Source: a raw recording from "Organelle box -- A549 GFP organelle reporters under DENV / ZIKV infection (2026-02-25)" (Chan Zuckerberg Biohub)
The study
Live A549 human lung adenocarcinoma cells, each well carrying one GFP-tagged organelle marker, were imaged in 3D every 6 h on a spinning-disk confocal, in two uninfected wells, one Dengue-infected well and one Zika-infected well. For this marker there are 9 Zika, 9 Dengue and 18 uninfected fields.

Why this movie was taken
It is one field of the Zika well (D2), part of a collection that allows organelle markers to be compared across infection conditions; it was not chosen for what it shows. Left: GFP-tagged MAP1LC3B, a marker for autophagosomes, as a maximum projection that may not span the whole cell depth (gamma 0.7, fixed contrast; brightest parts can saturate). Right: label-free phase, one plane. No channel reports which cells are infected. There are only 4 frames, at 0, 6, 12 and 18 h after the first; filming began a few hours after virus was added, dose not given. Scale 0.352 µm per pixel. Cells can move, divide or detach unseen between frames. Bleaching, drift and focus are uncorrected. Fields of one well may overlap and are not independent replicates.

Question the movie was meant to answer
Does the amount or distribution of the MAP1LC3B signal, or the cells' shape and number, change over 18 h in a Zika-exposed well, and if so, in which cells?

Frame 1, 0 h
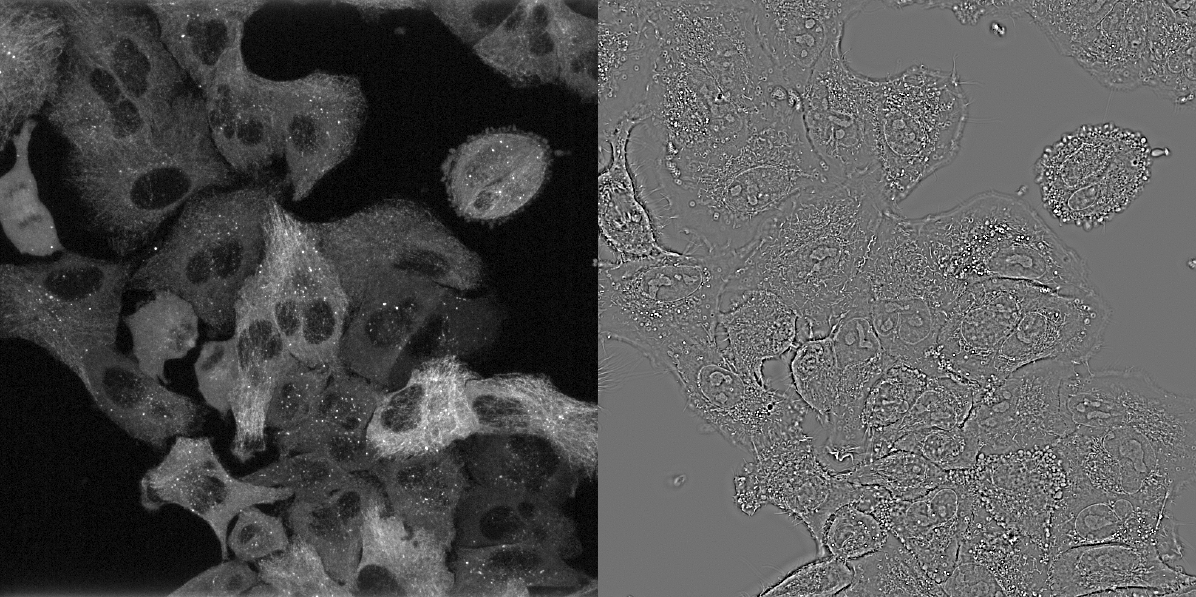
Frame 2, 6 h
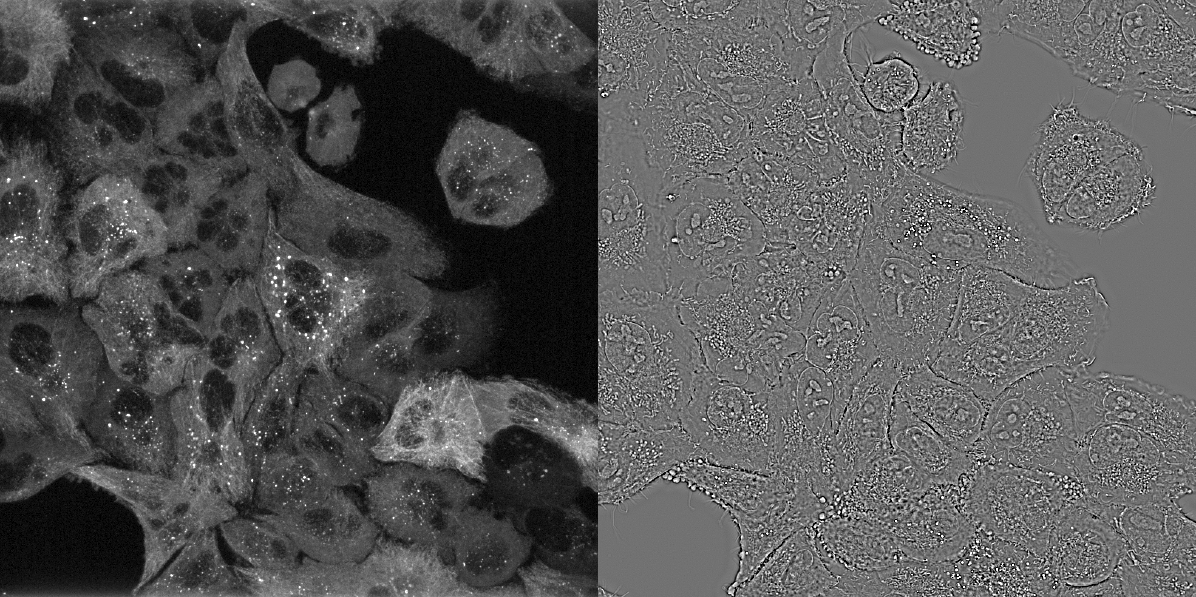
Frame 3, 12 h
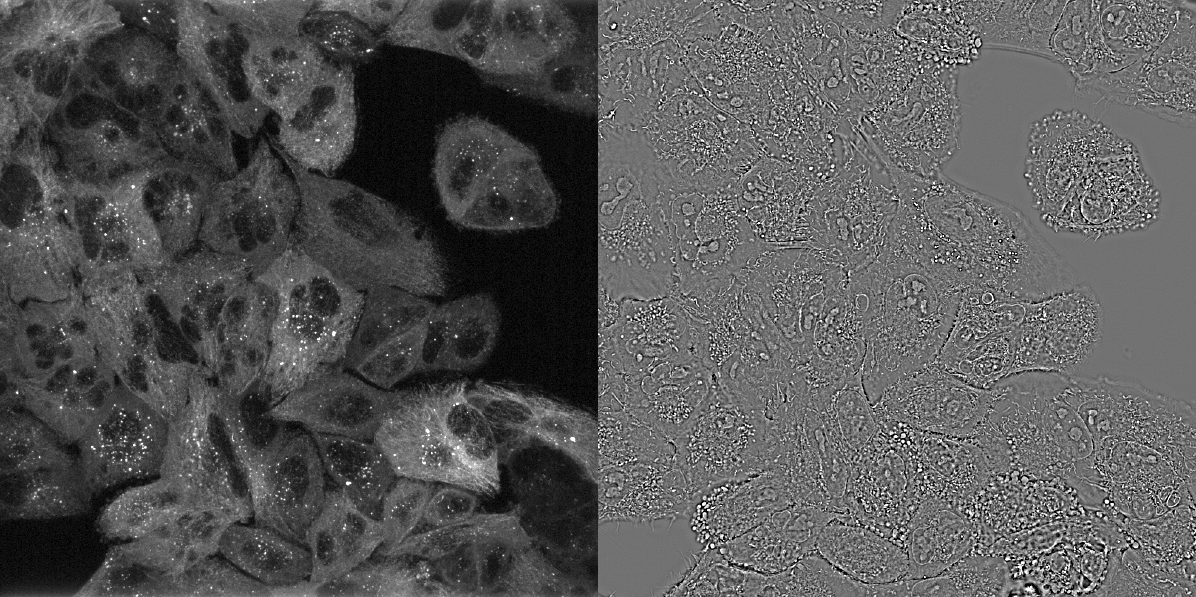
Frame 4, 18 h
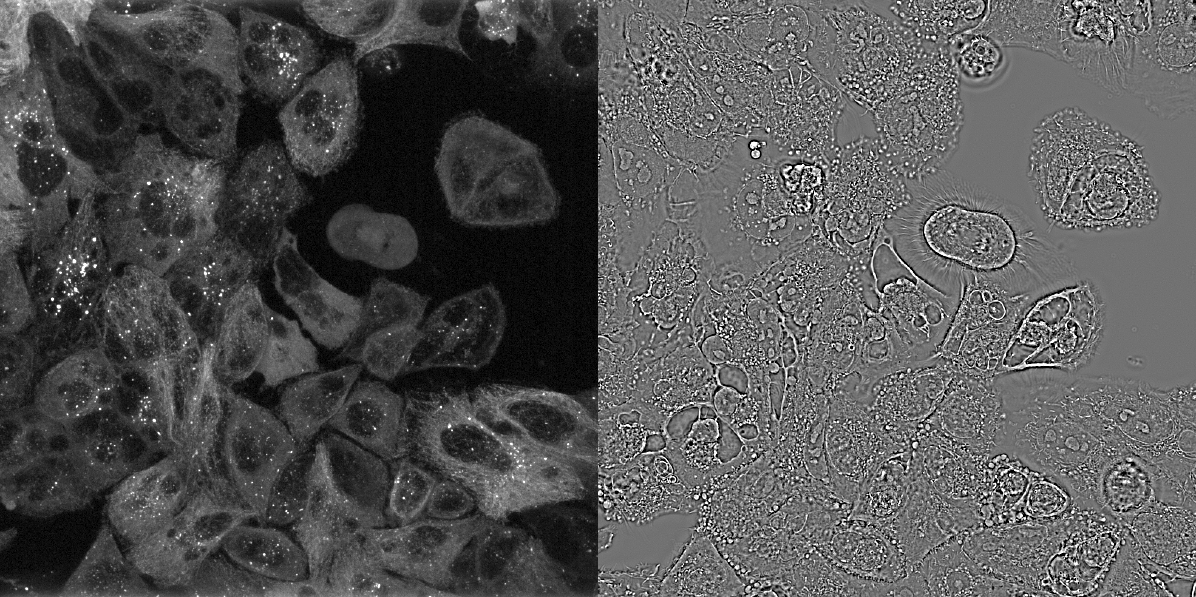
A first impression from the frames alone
LC3B-decorated fibres form curved, basket-like networks in cells that are not unusually bright. Seen: at 0 h fine fibres are clearest in the brightest, elongated cells and run roughly straight. At 18 h, cells of moderate brightness show sharp curved fibres following the cell outline and arching over the dark profiles, with dense bundles beside them; one oval cell already has such an outline at 12 h. Established: LC3 binds microtubules, and Zika has been reported in other cells to rearrange microtubules and intermediate filaments into cages around replication sites. Inference: the cytoskeleton may be reorganised, or more LC3B may be bound to it, and this is not only a matter of high tag expression. Crowding and rounding could also bend microtubules this way.

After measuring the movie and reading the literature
Fine curved marker fibres in crowded cells
In one Zika-exposed field, one cell clearly and a second more faintly show the autophagy marker along curved fibres after 18 hours; fibres as strong and as bent also occur in uninfected wells, although no uninfected patch examined had quite the same basket shape, and the cause is untested.

What cannot be tested comes first. No channel shows tubulin, vimentin or virus, and cells cannot be followed across 6 h. The identity of the fibres, their cause, and whether these cells are infected are therefore all untested.

What is seen: at 18 h one oval cell (A) carries a network of fine GFP-LC3B fibres with an arched rim, a second oval (B) has a fainter fibrous rim, and bundles lie between them. One oval outline is already there at 12 h. Fibres in moderately bright cells are also visible in 5 of 5 other fields: one Zika, one Dengue, three uninfected. So the reader is right that high tag expression is not required, but this is equally true without virus.

I compared fibre contrast in windows of equal size and moderate brightness. Of non-overlapping uninfected windows, 43 of 100 reach B and 32 of 68 reach the bundles: these are ordinary. Only 2 of 41 reach cell A, both in one uninfected field, so A is uncommon but not outside the control range. Curvature gives no support for bending: A and B match the uninfected medians, and the bundles are straighter than nearly all control windows. A second kernel gave the same conclusion. The field's median contrast does not rise steadily, although its last frame is the highest measured.

Evidence against the ordinary reading must be stated. Contrast is not shape: none of the seven strongest uninfected windows looked as basket-like as A to my unblinded eye. One basket-like, brighter cell is present in the other Zika field. Large smooth-walled vacuoles appear in phase at 18 h in this field and some in ZIKV_5, but not obviously in two uninfected fields. The uninfected fields are also less crowded, so crowding is not proved as the cause.

The maximum projection could make part of the basket by stacking fibres at different depths. GFP sharpness does not rise at 18 h, so refocusing alone is unlikely.

My best explanation, at about 65%, is LC3B on the normal microtubule array (established property, inferred here) following the outline of crowded or squeezed cells. Zika-driven reorganisation remains possible. The nearest paper opened reports vimentin and microtubule cages in Zika-infected A549 cells, around replication vesicles and the nucleus, unlike these peripheral fibres. Cages in SNB19 cells and NS5-induced peripheral nests in HEK-293T cells are related. What would be new is only live GFP-LC3B marking of such a basket, on one clear cell. Stained, density-matched wells would decide.

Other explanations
1) Zika-driven reorganisation (about 18%). Needs infected-cell labels and density-matched controls; not available. For: A's contrast and shape are uncommon in controls; basket-like cells in 2 of 2 Zika fields; large smooth phase vacuoles at 18 h in this field, some in ZIKV_5, none obvious in 2 uninfected fields inspected in phase at 12 and 18 h; cages published in infected A549. Against: 2 of 41 uninfected windows match A's contrast, curvature is ordinary, and the fibres trace the cell edge rather than a visible perinuclear factory.
2) More LC3B bound, or a soluble pool lost (about 12%). Needs tracked single-cell intensities; cannot be done over 6 h gaps. For: A's contrast; the field's highest median is at 18 h. Against: no steady rise.
3) Focus, projection or display (about 5% as sole cause). GFP sharpness does not rise, but the maximum projection can stack fibres from different depths into one apparent basket, and cell thickness or projection range may differ between frames.

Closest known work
Nearest opened: PMC13288479 (passages). A549 with Zika or West Nile; vimentin cage around clustered replication vesicles, and an unacetylated microtubule cage around these and the nucleus. Same cell line and virus; differs in fixed staining, perinuclear position and no LC3B fibres in passages read.
PMC8699624 (passages opened): Zika-infected SNB19 cells, 24 h, microtubule cage around the viroplasm; different cell and tubulin stain.
PMC11011779 (passages opened): NS5 overexpression in HEK-293T gives acetylated nested microtubules at the periphery; nearest in shape, but overexpression.
PMC12834135 (passages opened): non-lipidated LC3 in a dynein adaptor during influenza entry; not fibre decoration.
PMC12968617 (abstract only): vimentin cage in Dengue and Zika infection. PMC9555206, PMC7697661 (abstracts only): Zika-induced vacuoles in neural progenitors.
Left as new: only that GFP-LC3B marks such fibres in a live Zika-exposed A549 cell, one clear cell.

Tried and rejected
First anisotropy measure was dominated by noise and fell with brightness. A lineness ratio failed its synthetic test. Comparing region means with small tiles put A at the 97th percentile of 967 overlapping uninfected tiles, B and bundles at the 87th; this is not like for like and is replaced by a check. A check returned no output. Boundary-aligned curvature and basket counting were not automated. Four listed movies (ZIKV_2, ZIKV_6, DENV_4, uninfected1_8) were not opened (limit of five).

